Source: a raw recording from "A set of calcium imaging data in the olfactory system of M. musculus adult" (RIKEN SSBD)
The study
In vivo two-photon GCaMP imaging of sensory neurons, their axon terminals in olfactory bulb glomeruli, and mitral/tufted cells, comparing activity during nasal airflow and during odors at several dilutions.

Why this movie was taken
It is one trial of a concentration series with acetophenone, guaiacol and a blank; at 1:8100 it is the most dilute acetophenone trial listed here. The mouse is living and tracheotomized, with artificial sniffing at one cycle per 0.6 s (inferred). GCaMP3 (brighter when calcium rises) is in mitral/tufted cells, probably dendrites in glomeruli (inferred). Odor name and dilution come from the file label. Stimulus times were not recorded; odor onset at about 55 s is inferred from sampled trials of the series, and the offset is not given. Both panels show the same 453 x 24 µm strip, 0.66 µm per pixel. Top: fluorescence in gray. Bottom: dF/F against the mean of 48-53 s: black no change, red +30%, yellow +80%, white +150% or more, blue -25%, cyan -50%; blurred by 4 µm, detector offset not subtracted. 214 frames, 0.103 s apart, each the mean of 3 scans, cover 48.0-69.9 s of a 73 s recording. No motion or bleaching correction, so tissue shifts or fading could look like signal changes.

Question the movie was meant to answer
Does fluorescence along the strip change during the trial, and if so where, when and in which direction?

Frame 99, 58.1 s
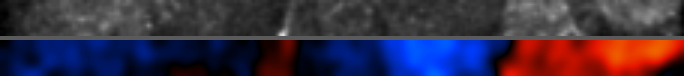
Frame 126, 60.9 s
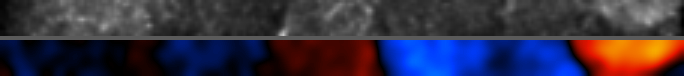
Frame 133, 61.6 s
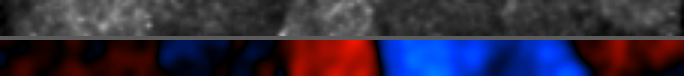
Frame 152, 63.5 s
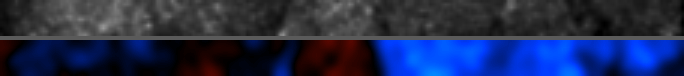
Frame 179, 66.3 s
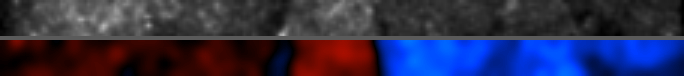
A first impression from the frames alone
The two acetophenone-excited glomeruli turn over on different clocks, and the later one recovers first. Seen: the strong responder falls from above 150% to rest at about 58.6 s and to 15-20% below by 59.2 s, while the end block still pulses at 60-75%. The end block collapses only near 61.1-61.8 s, undershoots by about 20%, then returns to near rest by 69.9 s. The first block remains about 25% low. Inference: the end block's timing fits odor removal, but the strong responder's excitation ends during a probably constant stimulus. Suppression duration therefore does not simply follow how recently a block was excited. A debt scaled to peak activity, or receptor-neuron depolarization block and adaptation in the more sensitive population, would give this order.

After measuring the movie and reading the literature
The stronger odor-driven glomerulus falls silent mid-odor
In three of three acetophenone trials in one mouse, the more strongly driven of two neighboring olfactory glomeruli dropped below rest within about four seconds and stopped following the sniffs until the recording ended, while its weaker neighbor stayed active about three seconds longer.

The missing tests come first: no receptor-terminal recording, odor sensor, repeat at one dilution or block of inhibition exists here, so the cause is untested. What follows is one mouse and five single trials.

The strong block returns to rest before the end block in 3 of 3 acetophenone trials. In the main movie it falls through +50% at 58.3 s and rest at 58.8 s, with four sub-strips agreeing, while the end block holds to 61.3 s and crosses rest at 61.9 s. Sniff-locked pulsing of the strong block falls to 13% of baseline by 59-61 s and stays at or below that. The end block's pulsing is more than doubled during the odor, drops to 12% at 63-66 s and is back to 59% by the end. There is no lateral shift. Running means and three-scan averaging blur times by about 0.3 s, much less than the gap.

Odor offset was not recorded. Two other blocks step up at about 61.0 s as the end block falls, so the strong block probably failed during the odor.

The recovery half is 1 of 3: the end block shows lasting silence only at 1:8100, and at the stronger doses it pulses harder than baseline afterwards.

A debt set by peak activity fits poorly. A third block is scarcely excited by acetophenone yet loses its pulsing in 3 of 3 trials, and the end block has similar peaks but opposite after-effects at 1:8100 and 1:100.

Adaptation or silencing of a strongly driven channel fits better. Of 15 excited block-by-odor responses, four collapse during the odor, and each is the block with the largest absolute rise in its trial. Both stronger doses shorten the strong block's response. Published imaging shows adapting glutamate input at higher concentration, with mitral/tufted calcium following it.

Several measurements go against a simple version. Under guaiacol two blocks peak equally at +129%, but one persists; a thin strip at +236% also persists. The 1:100 trial is not faster than 1:300. The same strip lasts longer, not shorter, at stronger acetophenone. The end block starts in the same sniff as the strong one. Lateral inhibition therefore stays a serious rival.

The nearest opened paper is PMC8059884. What remains possibly new is the after-effect, seen once per dose, and lingering odor or trial history could explain it. The source paper could not be found.

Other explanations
1. Debt scaled to the glomerulus's own peak (reader's first option): about 10%. For: in the main trial the larger responder stays silent longer. Against: D is barely excited by acetophenone (lower-panel peak -4 to +6%) yet keeps almost no modulation to the end in 3 of 3 trials. E peaks alike at 1:8100 and 1:100 (+136 and +144% gray) with opposite after-effects, and A and D under guaiacol peak alike with opposite fates.

2. Lateral or feedforward inhibition of mitral/tufted cells: about 35%, alone or combined. For: D drops within about 1 s of onset as S and E rise, in 3 of 3 acetophenone trials; blocks with equal peaks have different fates. Against: S is itself the most excited block when it fails; the published comparison found suppressed calcium nearly always accompanied by less glutamate (PMC8059884). Cannot be separated from input loss here.

3. Odor pulse ended near 58 s with E driven by something else: about 5%. Against: A, C and E switch near 61 s in the main trial, and S's collapse moves with dilution while that switch does not.

4. Motion, focus or bleaching: about 2%. Against: shift 0 px, abrupt block-specific changes, normal pulsing in neighboring blocks; no excitation of S or E in the blank.

5. Odor lingering after the valve closes, or carry-over from earlier trials: about 35% as a contributor to what happens after 61 s. Baselines of S and E differ between trials (S 0.173-0.213, E 0.122-0.155 across acetophenone trials). Not testable without a sensor and trial times.

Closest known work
NEAREST: PMC8059884 (opened). Same: mouse glomeruli, mitral/tufted dendrites, artificial inhalation, several concentrations; input that follows each inhalation at low dose becomes strongly adapting and less sniff-coupled at higher dose; in an awake example the most sensitive glomerulus adapts more while others facilitate; tuft calcium follows glutamate. Differs: glutamate is the main readout, and the passages read do not describe recovery order after the odor. LEFT AS NEW: at most the lasting loss of airflow-locked pulsing after the odor and the dose-dependent reversal of E's after-effect, both from one mouse, the second with one trial per dose.

PMC11908152 (opened): more sensitive mitral/tufted glomeruli are more non-monotonic with concentration; attributed to inhibition and stated not to be rapid adaptation.

PMC4672005 (opened): mitral/tufted spiking changes alike with concentration and adaptation across sniffs.

PMC7198493 (opened): receptor neurons can be silenced by sustained depolarization, mainly in OMP-knockout cells.

PMC5890244 (opened): stereotyped first-sniff responses to a strong ligand; no recovery order.

PMC3578271 (opened): OFF responses in juxtaglomerular cells; different cell type.

PMC3610170 (opened): response decay across sniffs; no silencing order in the passages read.

PMC4585128 (seen in search only): habituation after 30 s of odor, title attributing it to reduced peripheral input.

Lecoq et al. 2009 on peripheral adaptation in glomeruli: cited by papers above; searched for, not available, not read.

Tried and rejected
- 'Faster at every higher concentration': narrowed, since 1:100 is not faster than 1:300 for S or E.
- 'Larger peak means silence': rejected as a general rule; guaiacol A and the thin strip contradict it.
- Depth of undershoot as the measure of silence: rejected as primary because of offset and display gamma; sniff-band modulation used instead.
- Peak height or half-peak time of S across doses: weakened by clipping, replaced by fixed +100% and +50% levels.
- Pulse ending near 58 s: rejected.
- Block identity in the blank and guaiacol movies is approximate (profile correlation 0.69 and 0.63); for 1:300 and 1:100 the shift is -4 px at 0.82-0.83.
- COULD PROCESSING MAKE IT? Frames are means of 3 scans and crossings use a 0.6 s running mean, so times are good to about +/-0.3 s; S-to-E gaps are about 3-4 s. At 1:100, two of four sub-strips of E never reach rest, so E's crossing there is less secure, but S is still first. Clipping affects peaks only. The 24 um strip and 48-69.9 s excerpt hide neighboring glomeruli, earlier history and later recovery, so 'never recovers' means only up to 69.9 s.
- Failed scripts: a check, and a check partly; rerun as 27 and 16. A check's guaiacol listing was cut off; a check covers it.

